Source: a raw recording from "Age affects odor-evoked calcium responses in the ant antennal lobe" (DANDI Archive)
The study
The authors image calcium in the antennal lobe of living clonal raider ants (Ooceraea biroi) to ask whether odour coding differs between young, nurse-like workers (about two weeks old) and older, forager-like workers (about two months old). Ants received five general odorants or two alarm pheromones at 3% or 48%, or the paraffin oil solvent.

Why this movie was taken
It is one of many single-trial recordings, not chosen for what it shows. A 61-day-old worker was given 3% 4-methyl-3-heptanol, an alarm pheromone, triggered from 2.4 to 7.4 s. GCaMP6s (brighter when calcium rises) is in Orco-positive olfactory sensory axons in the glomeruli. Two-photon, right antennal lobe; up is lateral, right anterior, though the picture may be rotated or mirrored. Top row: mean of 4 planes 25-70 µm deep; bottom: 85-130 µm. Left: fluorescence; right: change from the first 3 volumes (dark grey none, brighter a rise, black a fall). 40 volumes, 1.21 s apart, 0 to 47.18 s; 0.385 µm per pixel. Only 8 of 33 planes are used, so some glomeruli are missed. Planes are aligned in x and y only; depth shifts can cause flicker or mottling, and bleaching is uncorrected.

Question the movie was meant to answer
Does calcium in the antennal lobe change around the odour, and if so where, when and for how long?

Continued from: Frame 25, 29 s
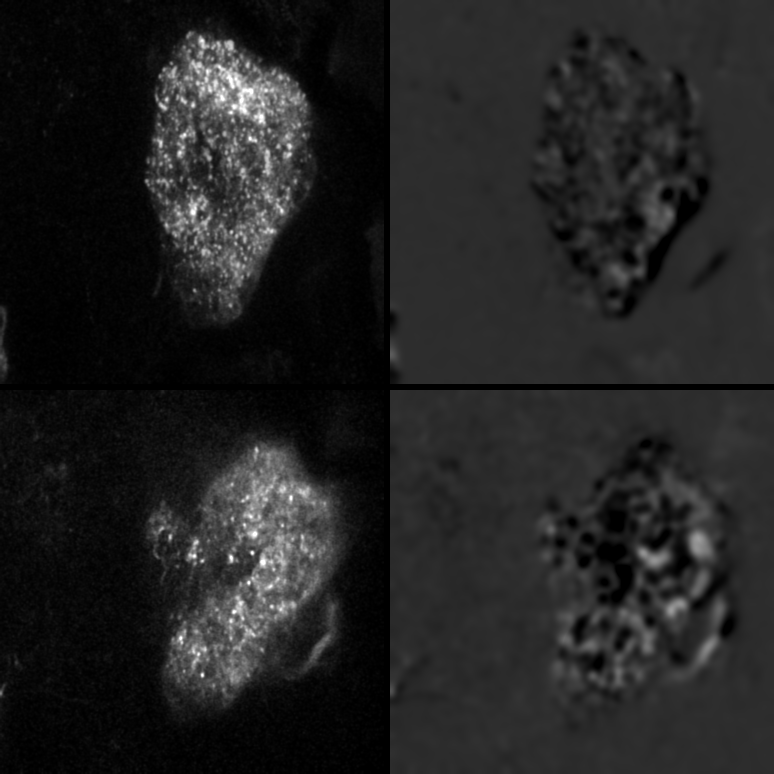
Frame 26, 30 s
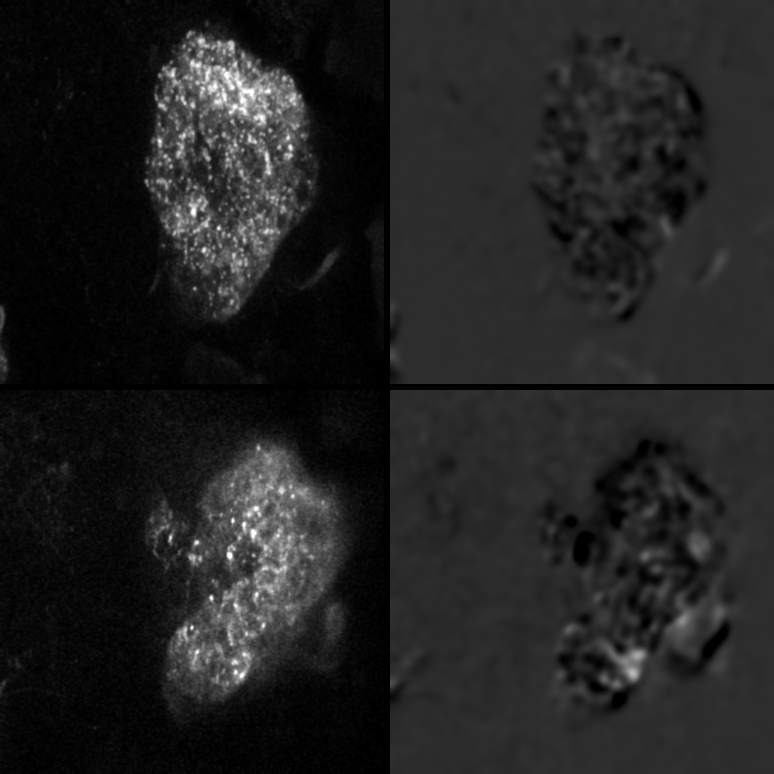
The edge glomerulus on the far arm again shows raised calcium about 23 s after the trigger ended, so its loss at 29 s was most likely its terminals leaving the sampled depth. They form a bright, irregular patch at the same edge, with bright puncta there in the fluorescence, and its receptor axons are probably still receiving spikes.

The strand makes the depth movement explicit: it disappears from the deep planes, leaving a dark band beside a pale area, while a bright streak appears beside the shallow lobe where there was a dark one at 29 s. The same structure has probably moved between the two depth ranges.

The outer glomerulus keeps its place but is much dimmer, so most of its jump at 29 s was also positional; a modest rise remains. The inner curved streak breaks into faint spots, as expected if it depends on tissue position. The shallow lobe's dark strand-facing border largely clears, leaving no local response.

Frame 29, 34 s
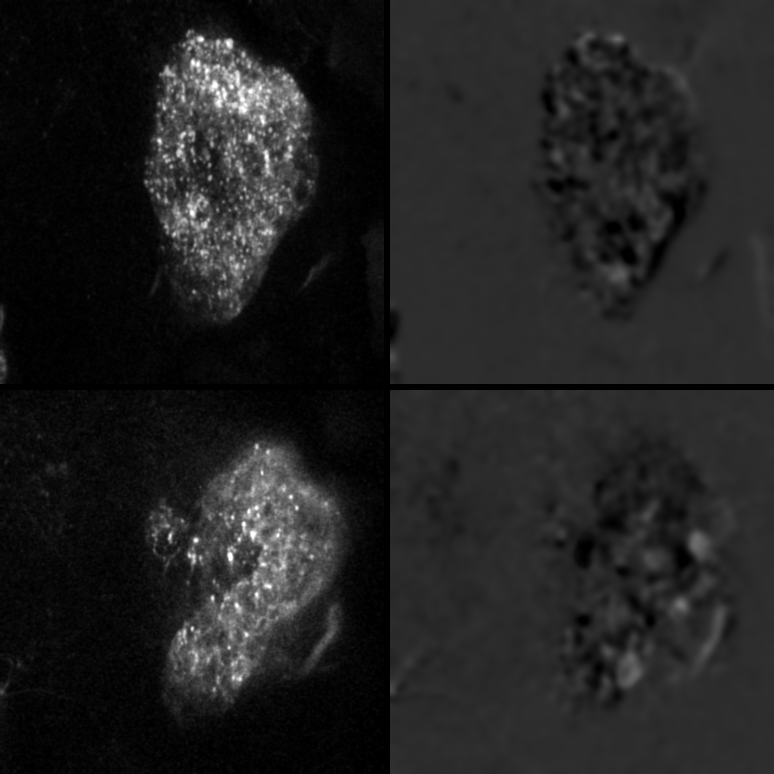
The edge glomerulus on the far arm is now losing calcium, while the outer glomerulus holds, about 26 s after the trigger ended. The brain goes through another cycle of movement: the deep strand reappears at 31 s, gives way to a dark band and pale area at 33 s, then returns as a thin bright streak. The edge patch is strongest when the strand is displaced, yet even then reaches only about half above rest, against two thirds or more in similar positions before 25 s. At 34 s it is a smooth oval much as at 19 s, in a closely similar tissue position, but only about a quarter above rest where it was about two thirds then. Its receptor axons are therefore probably firing less, as pheromone clears or the receptors adapt; the lobe as a whole has dimmed by only a few percent, too little for bleaching to explain it.

The outer patch stays in place and ends compact and bright, which argues against the decline suspected at 28 s.

A small patch near the strand shows at 31 s and 34 s, merging into the pale area between; the 28 s note may have dismissed this third site too firmly. The inner patch becomes rounded at 34 s after being streaky, but remains position-dependent. A faint spot at the shallow lobe's narrow end lies among dark mottling and is unconvincing.

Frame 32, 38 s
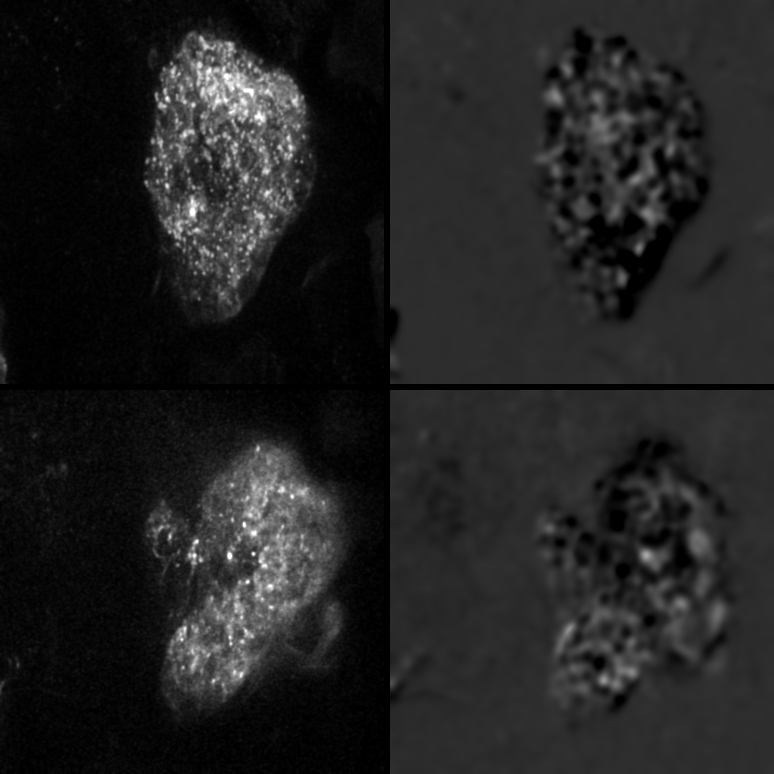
The outer glomerulus still carries calcium about 40% above rest some 30 s after the trigger ended, while the edge glomerulus has become hard to read in another whole-lobe shift. At 36 s the shallow lobe's mottling nearly clears, suggesting that part of the brain is close to its resting position, yet both deep patches remain. The edge one is compact with bright puncta, but only about as strong as the outer one, roughly half of what it was before 25 s. Their receptor axons were therefore probably still receiving spikes, the edge glomerulus fewer than before.

By 38 s the far arm is mottled throughout, and the edge patch has broken into spots beside a dark one. The inner patch brightens and the shallow lobe's strand-facing border darkens, as at 29 s. The edge patch came back after that loss, so its terminals have probably left the sampled depth again, on top of their slower decline. The strand is broader and fainter this time, so the position is not identical. The outer patch stays a smooth oval in place, and a spot persists at the possible third site. The coarse shallow mottling looks mechanical rather than like new recruitment.

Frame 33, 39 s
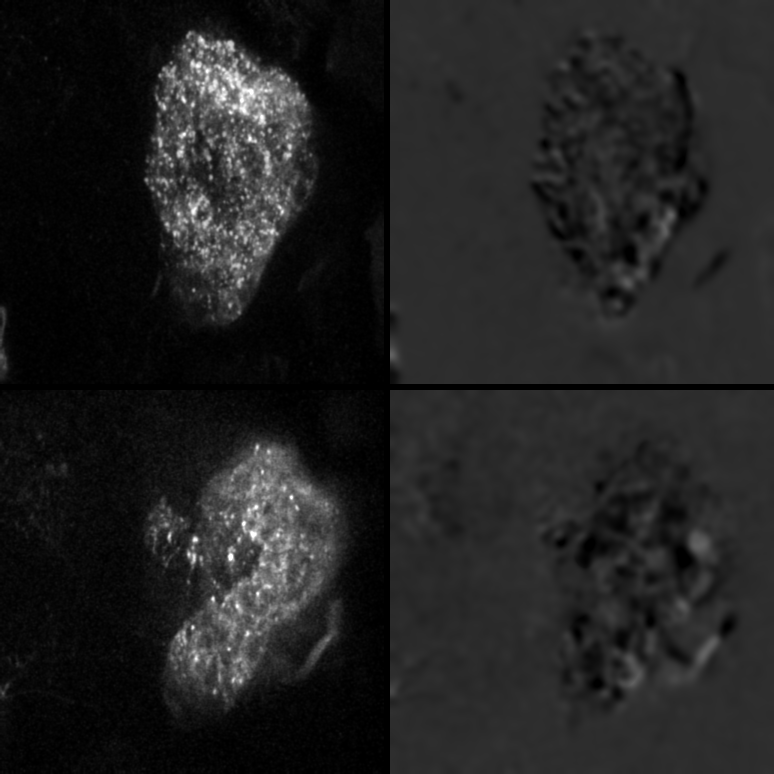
The edge glomerulus on the far arm is only weakly raised about 31 s after the trigger ended, although its outline partly recovers from the break-up at 38 s. It returns at the same site as a ring around a darker core, less than a fifth above rest. This patch was solid earlier, so displacement probably shapes the ring. The strand is a thin, bright streak, as it was at 19 s and 34 s, and over those three similar positions the edge terminals have fallen from about two thirds to a quarter and now lower still. Tissue position alone does not account for that, so calcium input to this glomerulus is probably fading.

The outer glomerulus stays compact and rounded, about a third above rest, as its surroundings change, consistent with continued sensory input. It is now the stronger of the two. A spot also persists at the possible third site, while the inner patch fades, again behaving as position-dependent. The coarse shallow mottling largely clears within one volume, confirming it as mechanical; the thin rise along the strand-facing border has dark partners and fits residual displacement.

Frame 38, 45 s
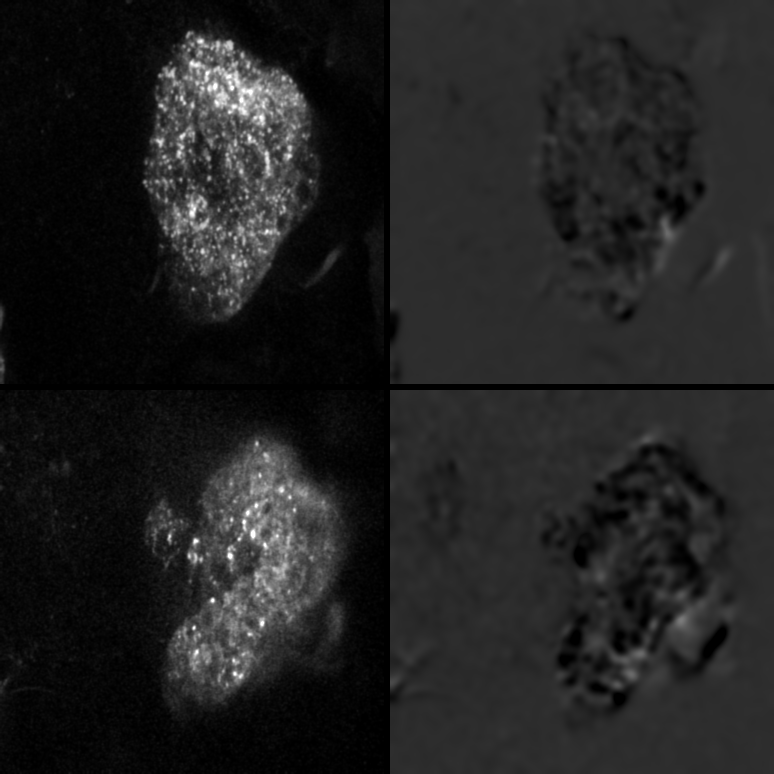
Both main glomeruli are losing their calcium signal by about 37 s after the trigger ended. The edge terminals on the far arm form a patch at 41 s, nearly vanish into mottling at 42 s, return as a smooth oval at 44 s and end as streaks and puncta. Recovery within a volume or two fits movement through depth, but even at its best in this interval the patch is less than a quarter above rest, well below its strength before 25 s.

The outer patch dims at 40 s, partly recovers at 41 s to more than a quarter above rest, then fades to about a tenth by 45 s. The strand has left the deep planes and appeared beside the shallow lobe, as at 30 s, but the outer patch was still almost 30% above rest then. Its input has therefore probably fallen too, some seconds later than that of the edge glomerulus. Pheromone clearing from the antenna, or adaptation of the receptor neurons, could end the input.

At 42 s the possible third site stands alone as a compact patch without the pale area, which modestly strengthens it as sensory input before it merges again. Widespread darkening of the deep neuropil probably combines displacement and bleaching; the shallow lobe shows no convincing local response.

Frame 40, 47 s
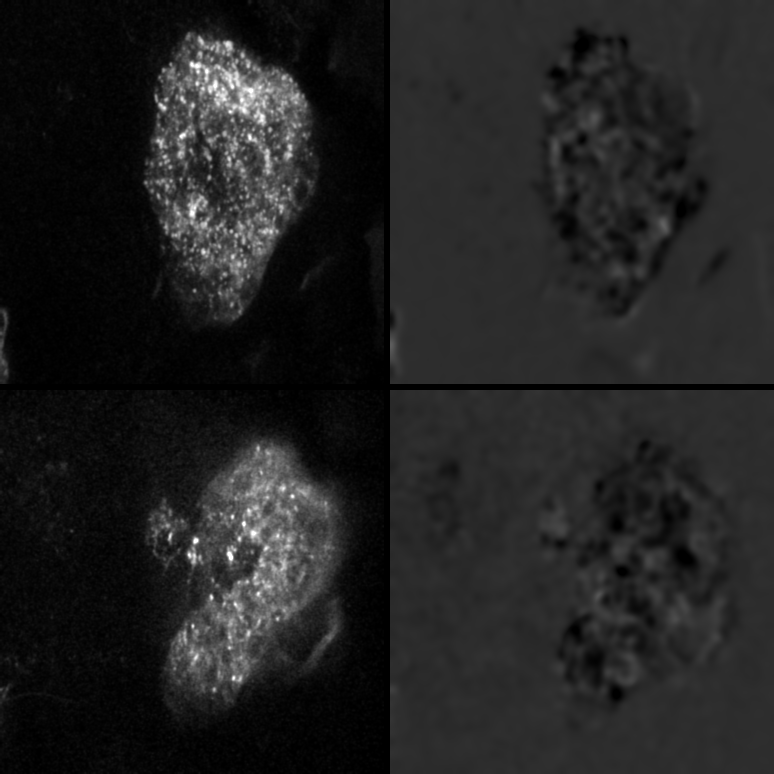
Both main glomeruli end the recording close to rest, each about a tenth above its resting brightness almost 40 s after the trigger ended, against a slightly dimmed lobe. The edge terminals gather into a rounded patch at 46 s, then become a dim ring at 47 s as the deep strand sharpens and the pale area beside it fades. A ring also appeared at 39 s with the strand similarly thin, so tissue position probably shapes it. The outer patch is faint at 46 s and only a diffuse haze by 47 s, so it looks weaker but is no lower. It was about a third above rest at 39 s in a similar position, so its receptor axons are probably firing less. The small cluster's late brightening has a dark partner and looks mechanical.

Overall, two deep glomeruli rose at about 8-11 s, after the trigger, stayed raised for tens of seconds and then subsided, with no convincing shallow response. Another trial of this ant with the same pheromone shows rises at both sites with a similar delay, and its propionic acid trial does not, so late-arriving, lingering pheromone is a better explanation than spontaneous firing.

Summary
Odour-gated receptors in the antenna drive Orco-positive sensory neurons, whose axons end in antennal lobe glomeruli. GCaMP6s there reports presynaptic calcium, the lobe's input. At 0 s the terminals glowed at rest. From 5 s the brain shifted repeatedly, mottling the neuropil, and a brief candidate at 3.6-6 s behaved like moving puncta.

From about 8 s, just after the trigger ended at 7.4 s, terminals at one edge of the deep far arm brightened, forming a compact patch by 11 s and peaking near twice their resting brightness at 13 s. A weaker patch, about 40% above rest, appeared on the outer side of the main deep neuropil from about 10 s. The edge patch vanished and returned at the same site several times, probably as its terminals left and re-entered the sampled depth. Beneath this flicker both signals subsided: the edge stayed near 75% until about 25 s and had halved by about 30-35 s, while the outer patch held until about 39 s. Both ended about a tenth above rest. The shallow lobe showed no convincing response.

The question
Yes, in two deep glomeruli: the far arm's edge (from about 8-10 s, mostly gone by 40 s) and the outer main neuropil (from about 10 s to about 41 s). The 13 and 25 s frames show both; 0 s shows neither. A third site near the strand, seen at 25, 34 and 42 s, remains doubtful.

No convincing response occurred during the trigger itself. In another trial of this ant with the same pheromone, matching sites rose with a similar delay, and another ant given it showed two similarly placed deep rises; this ant's propionic acid trial showed neither. That favours a pheromone response with several seconds of delivery delay. No solvent trial was compared, depth movement blurs onset and duration, and unsampled planes may hide other responses.

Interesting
1. The response starts about 6 s after the trigger and outlasts it by about 30 s. In carpenter ants, projection neurons respond within a second or so of odour delivery and usually recover within seconds (PMC2841603), so slow arrival and clearance of the odour is the likeliest cause here; slow receptor deactivation could add to it. I am fairly sure of the rise, less sure of the cause. A measured odour pulse with rapid washout and solvent trials would separate these.

2. The stronger edge glomerulus faded several seconds before the weaker outer one. Its receptors might need more pheromone, adapt faster, or be more inhibited presynaptically. Confidence is moderate: the fall holds when similar tissue positions are compared and is far larger than the lobe's dimming of under a tenth, but the relative timing rests on one trial. Tracking both glomeruli through all 33 planes at several doses, with a calcium-insensitive reference, would test it.

3. The brain shifted repeatedly from about 5 s, with the strand disappearing from the deep planes and a streak appearing beside the shallow lobe at 30 s. Muscle contraction or haemolymph pumping could drive this. Similar shifts occur in the same ant's propionic acid trial, so they need not be an alarm reaction. Filming body and antennal muscles during longer baselines and solvent trials would help.

